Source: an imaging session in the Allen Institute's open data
# Inhibitory neurons in visual cortex keep signalling a picture that has stopped changing

A motionless picture might be expected to fade from visual cortex within seconds. Among the inhibitory neurons of one mouse's primary visual cortex, it did not. When one striped pattern replaced another, most cells gave a brief burst. About half then dropped below their earlier level and spent the next 15 seconds or more climbing. From the first half second, the population also signalled which pattern was showing, including the position of its stripes. Twenty seconds after the last event on the screen, the cells still identified the picture nine times in ten.

The mouse, early in its training, made almost no use of this information. Its own licks raised the inhibitory population's activity about twice as much as a new picture did.

## The circuit and the experiment

Cortical inhibition comes from several families of cells. Parvalbumin (PV) cells inhibit the bodies of excitatory neurons, and somatostatin (SST) cells inhibit their dendrites. Cells containing vasoactive intestinal peptide (VIP) mainly inhibit SST cells, which inhibit them in return. Neurogliaform cells, common near the surface, supply slow and diffuse inhibition. Here the calcium indicator jGCaMP8s was targeted to all inhibitory families at once, so any assignment of a cell to a family is a guess.

The recording followed 593 cells for an hour, about 9.5 times a second. They lay in eight planes, 400 µm square, stacked from 34 to 306 µm deep through layers 1 and 2/3. Activity is given as fluorescence relative to baseline (% ΔF/F), and changes in it as percentage points.

The mouse, a female of nearly four months, was at the first stage of a change-detection task in which water must be earned. A stationary grating filled the screen and switched between vertical and horizontal 319 times, with no blank in between. Each picture typically stayed for 9 s, and at most for 49 s. A lick within a second of a switch earned water, and an early lick postponed the switch. Twenty switches came with free water and were not scored.

Each orientation came in two versions, called 1 and 2 here. The published design implies that these differ in which stripes are black and which are white (Groblewski et al., 2020). The images themselves were not available, so which pair was vertical is taken from the usual convention.

The mouse answered 44 of 299 scored changes, or 15%. Its habit of licking while it waited would have earned about 11% by luck, and it licked at 5 of 36 sham changes (14%), when the picture stayed the same. It fidgeted on its wheel but almost never ran.

## A new picture suppresses at least half of the inhibitory cells

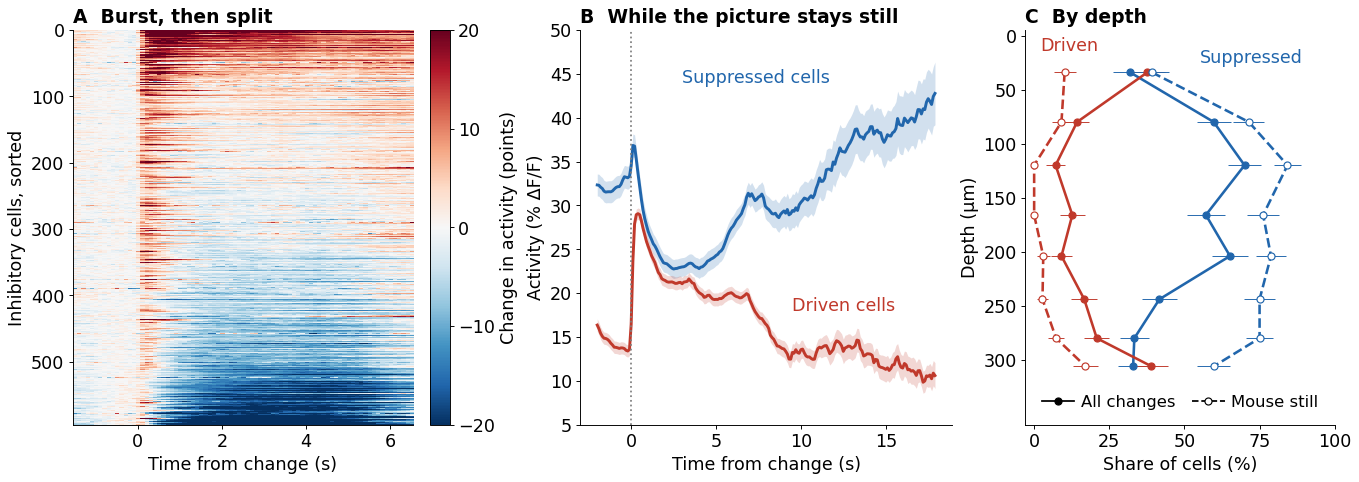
*Responses to a change of grating. In A, cells are ordered by one half of the trials and displayed for the other half. In B, each picture contributes for as long as it lasted. In C, dashed lines use only changes around which the mouse neither licked nor moved the wheel. Shading and error bars in all figures are standard errors.*

The first response was fast and widespread. Three quarters of the cells (446) increased their activity. The population reached half its peak within 0.1 s, peaked at about 7 points at 0.2 s, and was back at its starting level by 1 s. Some of this burst belongs to the neuropil, the mesh of fibres around each cell, but 55% of cells still showed it with that light fully subtracted.

Then the population divided. Between 1.5 and 4 s after the change, 285 cells (48%) were below their earlier level, falling on average from 33% to about 23% ΔF/F. Another 118 (20%) were above it. I call these the suppressed and the driven cells, although they are the two ends of a continuum. A cell's place on that continuum was very repeatable, with a correlation of 0.94 between separate halves of the trials.

The suppression was visual. It did not occur at sham changes, and it survived full subtraction of the neuropil in a similar number of cells (255). It was deeper, 15 points, on the 114 trials in which the mouse neither licked nor moved the wheel. The driven cells owed much of their sustained rise to behaviour, for it shrank from 8 points to 2.5 on those still trials. With the mouse still, 70% of all cells were suppressed and only 7% were driven.

Behaviour also shaped the pattern in depth. Over all changes, suppressed cells formed a band, making up 62% of cells between 80 and 204 µm, against 33% in the top plane and 34% in the two deepest. But deep cells responded strongly when the mouse was given water, typically rising by 10 points against 2 in the band, and this hid their suppression. On still trials, 78% of cells were suppressed in the band and 68% in the deepest planes. Only the top plane, in layer 1, stayed largely exempt, at 39%.

The likely mechanism is a wave of incoming excitation that reaches most inhibitory cells, followed by inhibition of some by others, or by a fall in the excitation they receive from their neighbours. In other work, high-contrast gratings suppress VIP cells, whose contrast preferences complement those of SST cells (Millman et al., 2020). VIP cells are therefore good candidates for some of the suppressed cells. Seven in ten is far more than their usual share, however, so other families almost certainly take part.

## The suppressed cells climb for as long as the picture stays

On the 57 occasions when a grating stayed for more than 15 s, the suppressed cells averaged 20% ΔF/F at 2–4 s, 29% at 9–10 s and 38% at 13–15 s. The climb showed no clear ceiling. Licking lengthens the wait and could have produced such a ramp, but the rise was just as large, 20 points, in the 13 long waits that contained no licks. Wheel movement did not increase over the same period.

The next change wiped out the gain. Unanswered changes lowered these cells by 21 points after waits longer than 12 s, and by 9 points after shorter waits. Their average activity therefore traces a sawtooth whose height reflects the age of the current picture. From moment to moment it was a poor clock, correlating with that age at only 0.35.

The driven cells moved the opposite way during long waits, from 20% to 13% ΔF/F, but this was mostly the aftermath of drinking. They fell by 15 points in waits that began with water and by only 2 in waits that began with an unanswered change. In the latter, the suppressed cells still climbed by 21 points. Release from the driven cells is thus a poor explanation of the climb, and weakening inhibitory synapses or growing excitation are better guesses. Slow growth has a precedent: with drifting gratings, VIP and PV responses grow over seconds while SST responses mostly decline (Heintz et al., 2022).

In trained mice, VIP cells are suppressed by familiar images and ramp up when an expected image is omitted (Garrett et al., 2020). The ramp seen here needed neither a blank screen nor skill at the task. It did have a shoulder at about 7 s, the earliest time the next change could come. That might be expectation, but the shoulder was not reliable on trials when the mouse kept still.

## The cells report where the stripes are, and the report lasts

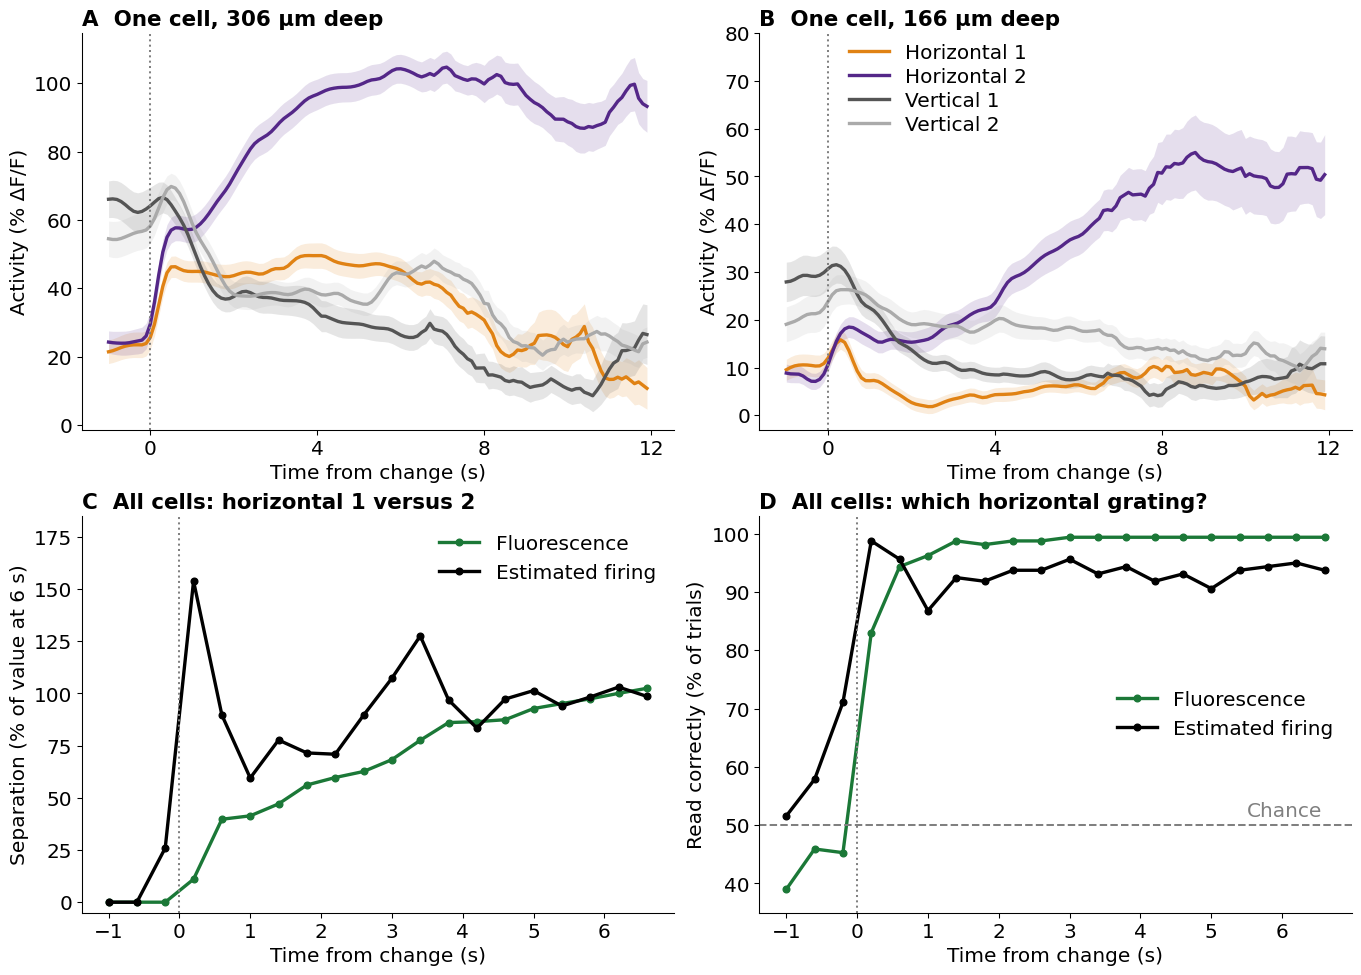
*Two strongly selective cells (A, B); how far apart the population's responses to the two horizontal gratings lay (C); and how often they identified the grating on held-out trials (D). Firing is estimated from fluorescence, which smears it slightly backwards in time.*

Inhibitory cells are often described as broadly tuned, pooling the activity of many neighbours. Pooling might be expected to erase the difference between two gratings of the same orientation. Yet 3 to 6.5 s after a change, 307 cells (52%) distinguished the two versions of at least one orientation. With the picture labels shifted to the wrong trials, fewer than one cell did so on average.

The horizontal pair was distinguished by 270 cells, with a median difference of 13 points, and the vertical pair by 112. By comparison, 205 cells distinguished horizontal from vertical. Stripe position mattered in 74% of the driven cells and in 41% of the suppressed cells. Neighbouring cells could have opposite preferences, and subtracting the neuropil did not reduce the count, so stray light from the screen is an unlikely source.

The signal arrived with the burst. In the first 0.4 s, the population's fluorescence already told the two horizontal gratings apart on 83% of trials, and its estimated firing did so on 99%. The differences in fluorescence then kept growing. They were reliable in 65 cells between 0.3 and 1.3 s after the change, and in 303 between 5.5 and 6.5 s. The population's separation of the two horizontal gratings doubled over that time, whether or not the mouse moved. The cell in panel B separated them within about a second and went on brightening until 9 s.

Much of this slow growth is probably calcium accumulating inside the cells. In estimates of firing, which discount the accumulation but are not calibrated for these cell types, the separation was greatest during the burst, at 1.5 times its later level. It then dipped and recovered about 1.3-fold. A lingering trace of the previous grating, visible for several seconds in fluorescence, largely vanished in those estimates and should not be taken for a memory.

The firm result is that the signal lasted. Activity in the final second of a presentation identified which of the four pictures was showing on 92% of held-out trials, where orientation alone would give 50%. It was right for 26 of the 29 pictures that had stood for more than 20 s.

The probable source is input from neurons whose receptive fields lie on a dark or a light stripe, strongest when the stripe appears and sustained afterwards. Blinks and small eye movements, which were not measured, may help to keep that input fresh.

## Stripe position is signalled most at depth, and is loosely mapped

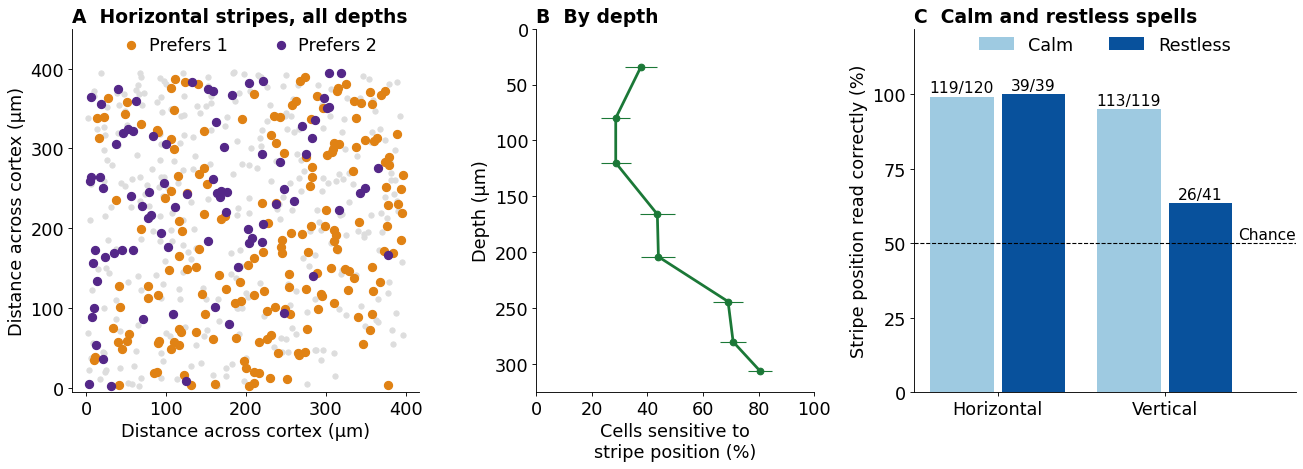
*Cells preferring each horizontal grating, seen from above (grey cells had no reliable preference); sensitivity by depth; and the accuracy with which the population signalled stripe position.*

Sensitivity to stripe position increased with depth. It was present in 31% of cells in the top three planes and in 75% of cells in the two deepest. Fluctuations shared by the whole population hid some of it in the upper cells, and with those discounted the shares were 51% and 77%. The deeper cells lie nearer layer 4, the main recipient of thalamic input, and probably inherit more of its separation between light and dark. A greater share of PV cells at depth could add to the effect.

Preference also shifted across the cortical surface. Among cells that distinguished the horizontal gratings, 93% in one third of the field preferred version 1. In the opposite third, about 250 µm away, 45% did. The gradient ran the same way in all eight planes, though it explained only 7% of the variation between cells. A cell's preference correlated modestly with that of cells above and below it (0.31, or 0.28 with the neuropil fully subtracted). The neuropil itself was more smoothly organised (0.66).

This is probably the map of visual space showing through. A stationary stripe falls on one strip of cortex and biases the whole column beneath it, while individual cells scatter widely around the bias. The map was incomplete, however. Cell bodies showed no such arrangement for the position of vertical stripes, or for orientation.

## In restless spells, only the signal for vertical stripes weakens

In calm periods, the population signalled the position of vertical stripes correctly on 95% of trials. In the most restless quarter of trials, judged by wheel movement over the surrounding half minute, accuracy fell to 63%. Horizontal stripes were read correctly on 99% of trials when calm and 100% when restless, and their signal kept nine tenths of its strength. A general loss of image quality or of visual responsiveness should have harmed both.

Eye movements offer an explanation. Head-fixed mice shift their eyes mainly sideways, by about 12 degrees, when they try to turn their heads (Meyer et al., 2020). A sideways shift moves vertical stripes across the retina and leaves horizontal stripes where they were. If that is the cause, the cells went on reporting the retinal image faithfully while the eye pointed elsewhere. It would also explain why fewer cells distinguished the vertical pair overall.

This remains a guess, because eye position was not available and the pattern was noticed after the fact, in a small number of restless spells. One related prediction failed: brief twitches evoked no more activity during vertical stripes than during horizontal ones.

## A lick or a twitch recruits nearly every cell

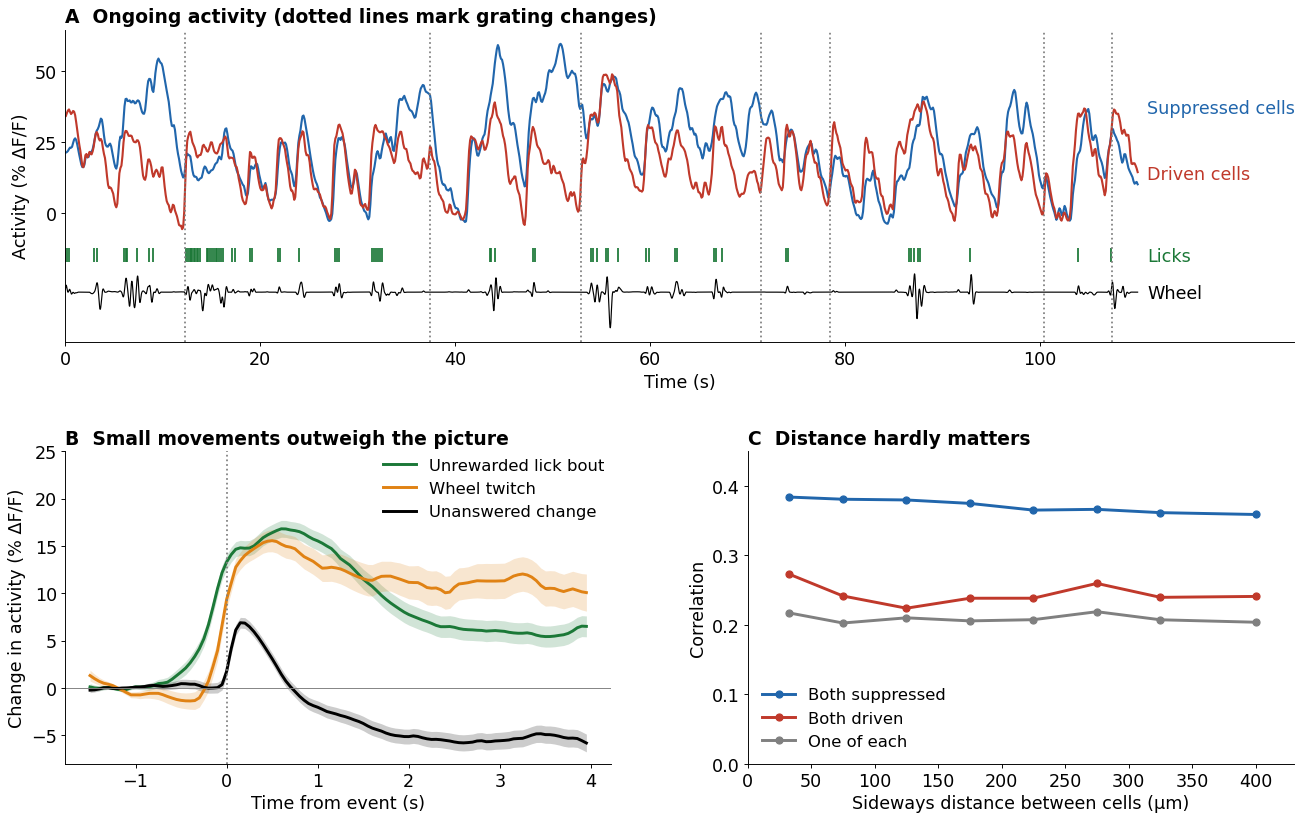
*Nearly two minutes of ongoing activity; the average response of all cells to three kinds of event, each measured from the level just before it; and correlations between cells in different planes, with average visual responses removed.*

The largest signal in this circuit came from the mouse itself. Unrewarded lick bouts, well away from any change of grating, raised activity in 97% of cells, by 15 points on average. Wheel twitches of a few millimetres, without licking, raised it in 88%, by 12 points. About half of the twitch response was recovery from the lull that preceded it: against activity a few seconds earlier, twitches added 5 points and licks 13. Suppressed and driven cells rose together. The wave was half formed 0.14 s before the tongue touched the spout, about when the wheel began to move.

Across the hour, licking, wheel movement and reward predicted 19% of the average cell's variance on held-out data. The pictures predicted 6.5%. Motion of the brain is an unlikely explanation, since it should brighten some cells and dim others. Only six cells dimmed with licking, and 89% still brightened with the neuropil fully subtracted.

A single shared fluctuation carried 32% of all the variance, and it ignored distance. Cells in different planes correlated at 0.30 when less than 50 µm apart sideways and at 0.29 when more than 300 µm apart, or 0.20 at both distances with the neuropil fully subtracted. Depth mattered slightly more, with correlations falling from 0.31 between nearby planes to 0.25 between distant ones. Response type mattered most. Pairs of suppressed cells correlated at 0.37, pairs of driven cells at 0.24 and mixed pairs at 0.21. The suppressed cells thus act as a loose ensemble spread across the field.

Running is known to activate VIP, SST and PV cells together during visual stimulation (Pakan et al., 2016). Here a similarly broad recruitment occurred without running. The probable cause is a widely broadcast signal of arousal or movement, carried by acetylcholine, noradrenaline or long-range cortical fibres. This recording cannot separate arousal from the movement that accompanies it.

## The cortex registers the changes that the mouse ignores

The mouse let 255 changes pass. On 96% of them, the inhibitory population signalled the change within 0.4 s, with false alarms at under 1% of comparison moments. The burst averaged 5.6 points on these misses. On the 17 hits where the lick came late enough not to overlap it, the burst was much the same, at 6.4 points.

Hits did look different afterwards. The suppressed cells fell by 12 points on misses and did not fall at all on hits. But an unrewarded lick bout raised the same cells by 12 points over a comparable interval, enough to explain nearly all of the difference without a separate reward signal. Activity was also lower just before hits than before misses (16% against 25% ΔF/F). This reflected the mouse holding still before it licked: ahead of misses on which it was equally still, activity was 17%.

The visual responses did not habituate over the hour. On unanswered changes, the burst measured 4.8 points in the first quarter of the session and 6.2 in the last, and the suppression 13 and 11 points. Neither trend was reliable. Activity patterns from the first 20 minutes identified the picture on 91% of trials in the last 20, even though the focal planes drifted by 7 to 14 µm.

In this one mouse, the inhibitory circuit already carried a dependable signal that the picture had changed, a lasting description of the picture and a rough measure of its age. What the animal had yet to learn probably lay in connecting such signals to its licking, although motivation may also have been short: a fifth of the scored changes came when it had not licked for half a minute.

